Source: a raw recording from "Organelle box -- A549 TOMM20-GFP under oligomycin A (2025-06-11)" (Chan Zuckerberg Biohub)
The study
Live, uninfected A549 human lung adenocarcinoma cells, endogenously GFP-tagged at TOMM20 (mitochondrial outer membrane), were given oligomycin A (0.5 or 5 µM), which blocks mitochondrial ATP synthase, or the vehicle DMSO, 3 h or 21 h before the first frame. Each of the six conditions has 9 fields.

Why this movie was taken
It is one field of well 06 (5 µM, added 3 h before the first frame), one of many collected to compare doses, times and vehicle; it was not chosen for what it shows and may be uneventful. Top left: TOMM20-GFP, maximum projection that may not span the whole cell depth. Top right: brightfield, one plane. Bottom left: nuclear stain. Bottom right: merge, GFP green, nuclei magenta. Spinning-disk confocal, 0.349 µm per pixel. Only 3 frames, at 3, 4 and 5 h after treatment (the archive's general text says four time points), so cells can move, divide or detach unseen. Fluorescence is reduced in size, with fixed contrast and gamma 0.7; the brightest parts can saturate. Bleaching, drift and focus are uncorrected. There is no pre-treatment frame; fields of one well may overlap and are not independent replicates.

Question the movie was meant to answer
Do mitochondrial distribution, TOMM20-GFP signal, nuclei or cell shape change between 3 and 5 h after 5 µM oligomycin A, and if so how?

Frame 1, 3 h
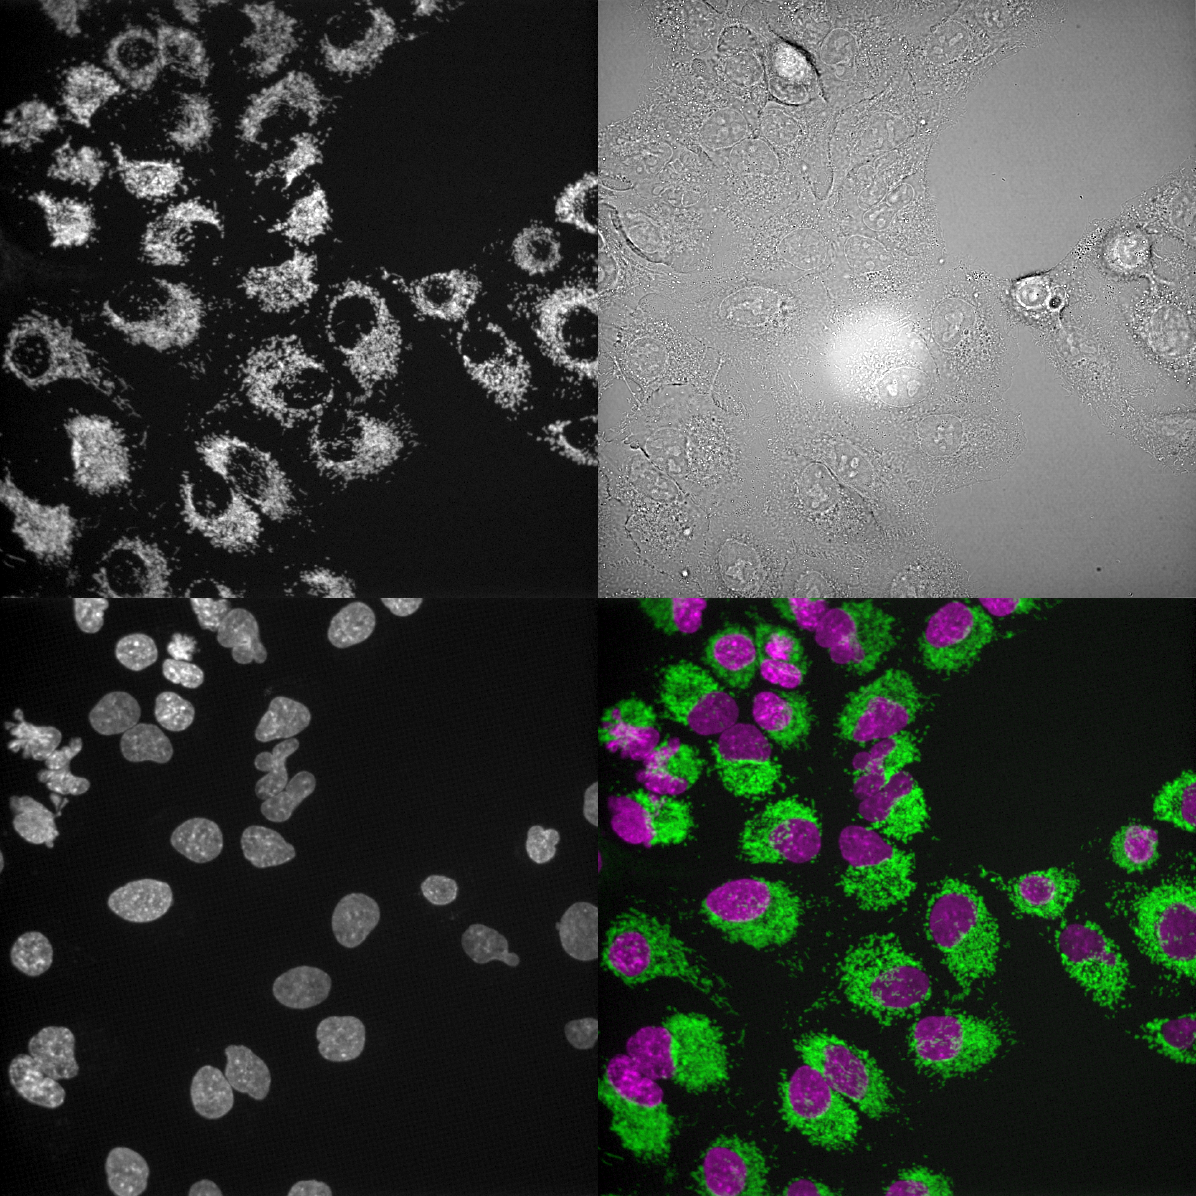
These A549 lung adenocarcinoma cells make ATP by both glycolysis and oxidative phosphorylation, in which protons pumped out by the respiratory chain flow back through ATP synthase. Oligomycin blocks that return path, so respiration slows, membrane potential tends to rise and the cells must lean on glycolysis. TOMM20, a receptor for imported proteins, marks the outer membrane, so its GFP signal shows where mitochondria lie and what shape they have, but not their potential or ATP output.

After 3 h of drug, the cells are still mostly spread and attached beside an open, cell-free area, with only a few compact, rounded ones. Their mitochondria look like dots and short rods rather than long connected tubules, and they crowd around the nucleus, often as a crescent on one side. Isolated peripheral mitochondria average about 1.7 µm long, against about 2.3 µm in a vehicle field of the same age, where long tubules are common; a second 5 µM field looks like this one. Fragmentation is therefore probably an effect of the drug, although three fields cannot prove it. In other cells, energy stress drives such fission through AMPK, its target MFF and DRP1 [PMC11451547], a likely route that nothing here reports. The perinuclear clustering is harder to assign.

Most nuclei are smooth ovals, but several are lobed, budded or clumped into irregular groups. Faulty divisions or nuclear deformation could produce these shapes. Lobed nuclei also occur in vehicle fields, so they need not be drug damage.

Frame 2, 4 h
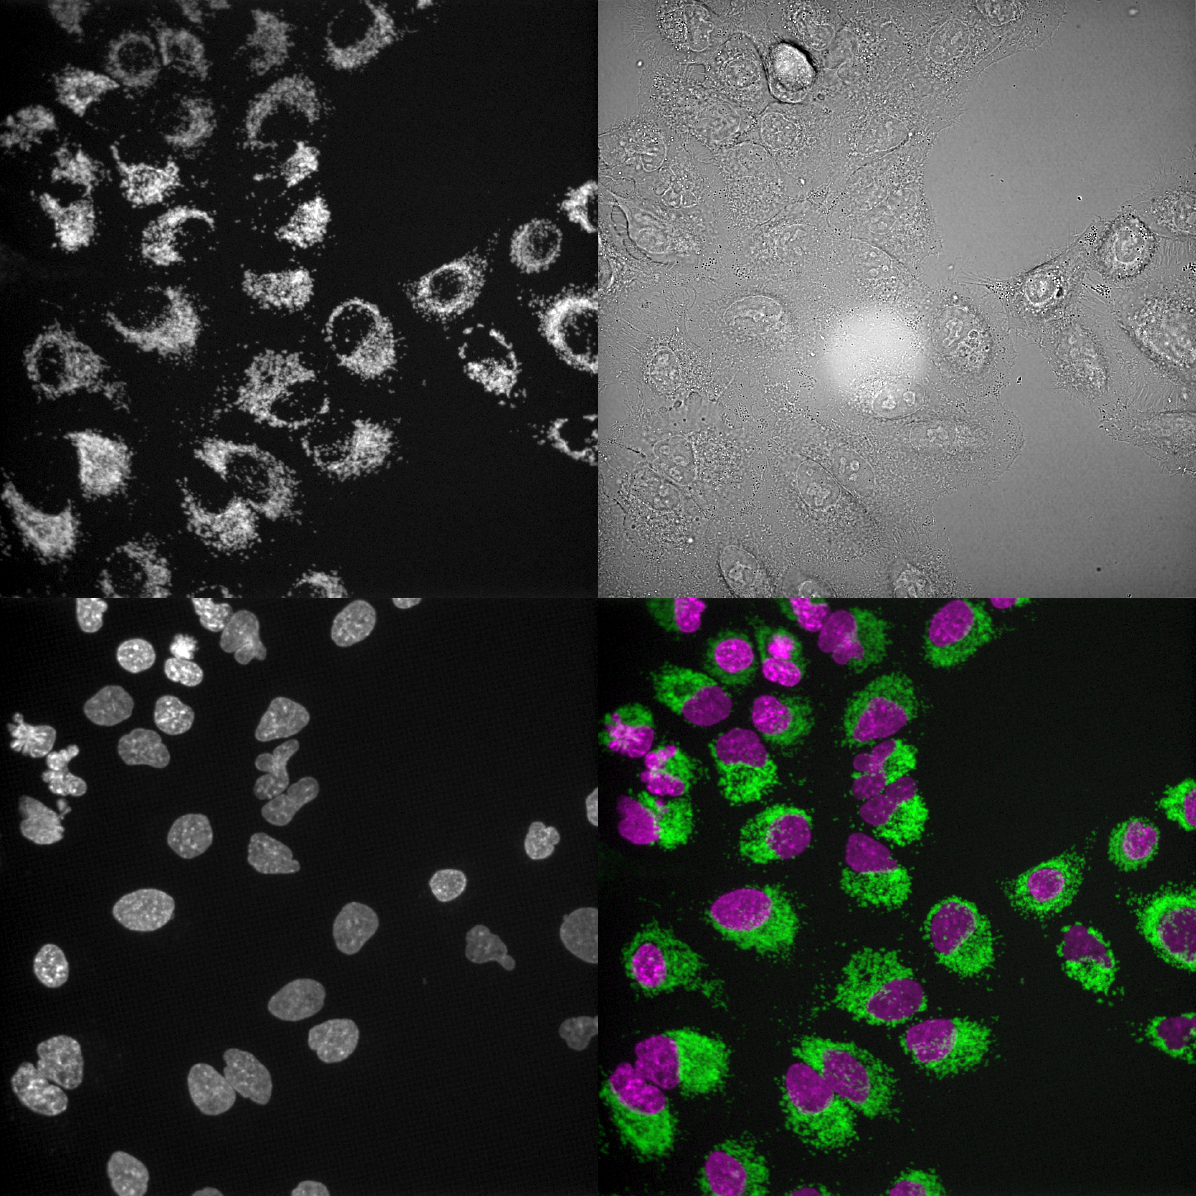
Over this hour the cells begin to withdraw their thin margins while their bodies stay attached. Fine fibres now radiate over ground that cytoplasm covered at 3 h, small gaps open between neighbours at upper left, and outlying TOMM20-marked mitochondria become sparser, with the area they occupy falling by about a fifth. The cell at the left edge shows this best: its nucleus moves about 8 µm toward its mitochondrial tail, becoming narrower, while fibres are left on the ground behind it and the tail shortens. Beside the gap, one cell's mitochondria draw into a patchy rim around its budded nucleus. Withdrawal of cell edges can carry mitochondria inward, and dynein-driven transport could add to it. A vehicle field loses outlying signal to a similar extent, so this step is not specific to oligomycin; focus and bleaching may also contribute.

Energy supply still supports shape change: two compact cells across the gap flatten, and their mitochondria cover nearly a fifth more area. One of them already bridged toward its neighbours at 3 h. It now keeps a thin, fibre-tipped process toward the gap, from which most mitochondria have withdrawn, so it is spreading around the nucleus while pulling back at its tip. Glycolytic ATP probably sustains this actin-dependent work. A rounded cell near the top becomes rounder.

The lobed and clumped nuclei largely keep their forms, and no clear division or loss is visible. That weakens the idea of rapidly progressing nuclear damage and favours longer-lived abnormalities, perhaps predating the drug.

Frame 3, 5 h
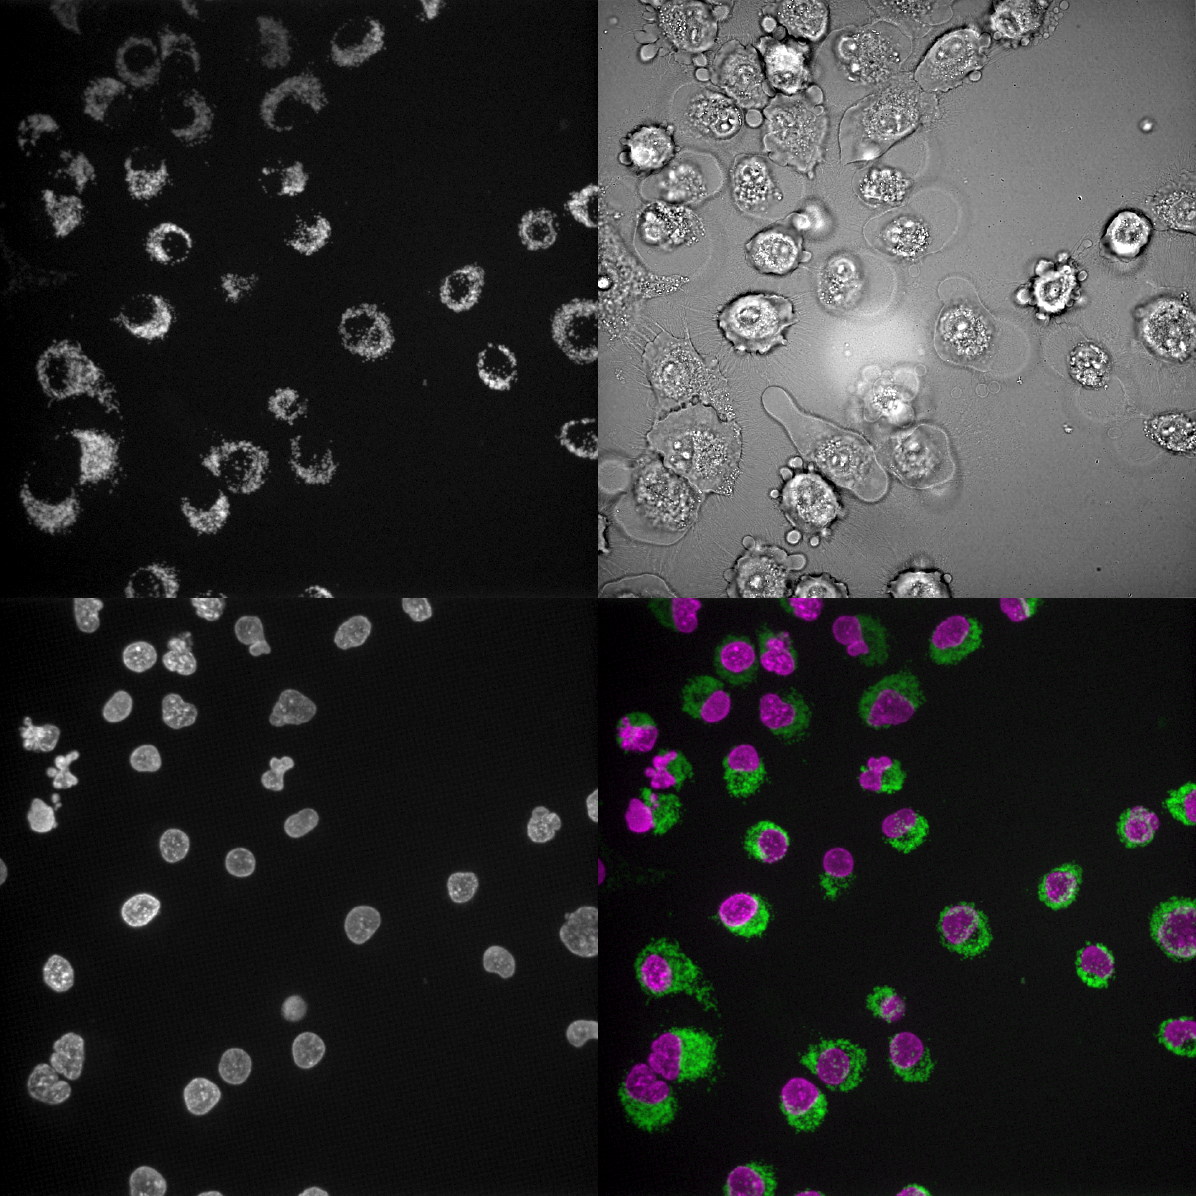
Between 4 and 5 h most cells lose their spread shape, turning the marginal withdrawal of the previous hour into general collapse. They pull back to compact, granular bodies, some leaving thin retraction fibres. Many carry small blebs, including the once-compact cell that had flattened by 4 h, and many others raise large, smooth, organelle-poor blisters. A few at lower left keep broad contact with the substrate, although fibres fringe them, one bears a blister and their nuclei also shrink, so cells differ in extent or timing.

Mitochondria collapse with the cytoplasm into tight perinuclear caps and rings. TOMM20-GFP does not brighten despite this packing, and the upper-left cells dim most; bleaching, or cell bodies rising out of the projected depth, may contribute. Nuclei typically shrink by about a third in area without obvious fragmentation, and only some become rounder. The nuclear stain is on average no brighter, which gives no support to general chromatin condensation; loss of spreading tension is a likelier cause, with water loss possible. The budded nucleus beside the gap loses its tail, whereas the lobed nuclei at upper left keep their lobes.

In other cells, severe ATP depletion weakens the links between membrane and cytoskeleton, and pressure then raises blebs [PMC3513597], which could explain the blisters here and would favour necrotic injury. ROCK-driven blebbing remains possible. Culture or imaging stress must also contribute or suffice in some cells, because part of a vehicle field rounds up, blebs and shrinks its nuclei over the same hour. The collapse is more widespread here, but single fields cannot separate a drug effect from chance.

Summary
A549 cells can make ATP by glycolysis when oligomycin blocks ATP synthase, and that ATP must sustain actin tension, adhesion and ion pumping. At 3 h most cells are spread, with short, dot-like TOMM20-marked mitochondria clustered around nuclei, often on one side. A vehicle field of the same age has longer tubules, so this fragmentation is probably a drug effect. By 4 h cells withdraw thin margins, leaving fine fibres, and outlying mitochondria thin out, yet cell bodies stay attached and two compact cells across the gap flatten, so energy supply still supports shape change there.

Between 4 and 5 h most cells contract into granular bodies, with small blebs or large, smooth, organelle-poor blisters. Mitochondria are drawn into perinuclear caps and rings, and nuclei typically lose about a third of their area without obvious fragmentation or a brighter stain. A few cells at lower left remain broadly spread. The one-hour gap hides the order of these events. ATP exhaustion is a plausible contributor, but no ATP, membrane potential or death marker was recorded. Part of a vehicle field also rounds up and blebs by 5 h, so culture or imaging stress is at least part of the story.

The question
Partly answered. Cell shape and nuclei clearly change, mainly between 4 and 5 h: most cells retract, bleb or blister, and most nuclei shrink, with only some becoming rounder. The area occupied by mitochondria falls by about a fifth by 4 h and by more than half by 5 h, when cytoplasmic retraction could carry them passively. TOMM20-GFP also dims, most at upper left, but bleaching, focus and projection prevent a conclusion about protein or mitochondrial amount.

The comparison fields divide these changes. Short mitochondria at 3 h appear in both 5 µM fields examined and not in the vehicle field. The early thinning of outlying mitochondria is similar with vehicle. The later collapse is shared but more widespread here: 21 of 25 tracked nuclei shrink appreciably in the last hour, against 12 of 25 with vehicle. A 0.5 µM field also shrinks its nuclei strongly, while a 21 h vehicle field barely does. Drug may therefore sensitise cells to a common stress, but one field per condition cannot show it.

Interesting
First, some cells form many small blebs while others raise one broad, smooth blister that excludes granules. These could be contractile blebbing and swelling injury, respectively, or stages of one process. The difference is clear, its meaning uncertain. Minute-scale imaging with a ROCK inhibitor, a caspase reporter and a membrane-impermeant dye would test this, with vehicle and unilluminated wells alongside.

Second, neighbouring lower-left cells stay broadly spread, with dense mitochondria, while most others collapse. They may have greater glycolytic reserve, stronger adhesion or simply later timing; their fringing fibres, one blister and shrinking nuclei favour timing. That they still spread at 5 h is clear; viability was not measured and the reason is a guess. Longer imaging with an ATP sensor, with and without glucose restriction, would help.

Third, strongly lobed nuclei sit together at upper left and stay lobed through 5 h, whereas the budded nucleus beside the gap loses its tail. Lobed nuclei also occur in vehicle fields, so they are probably a feature of this culture rather than of the drug. The lobed cells may be related descendants of faulty divisions, while the tail may have depended on cell tension. Confidence is moderate for shape, low for origin. Pre-drug lineage imaging and lamin labelling could test both.

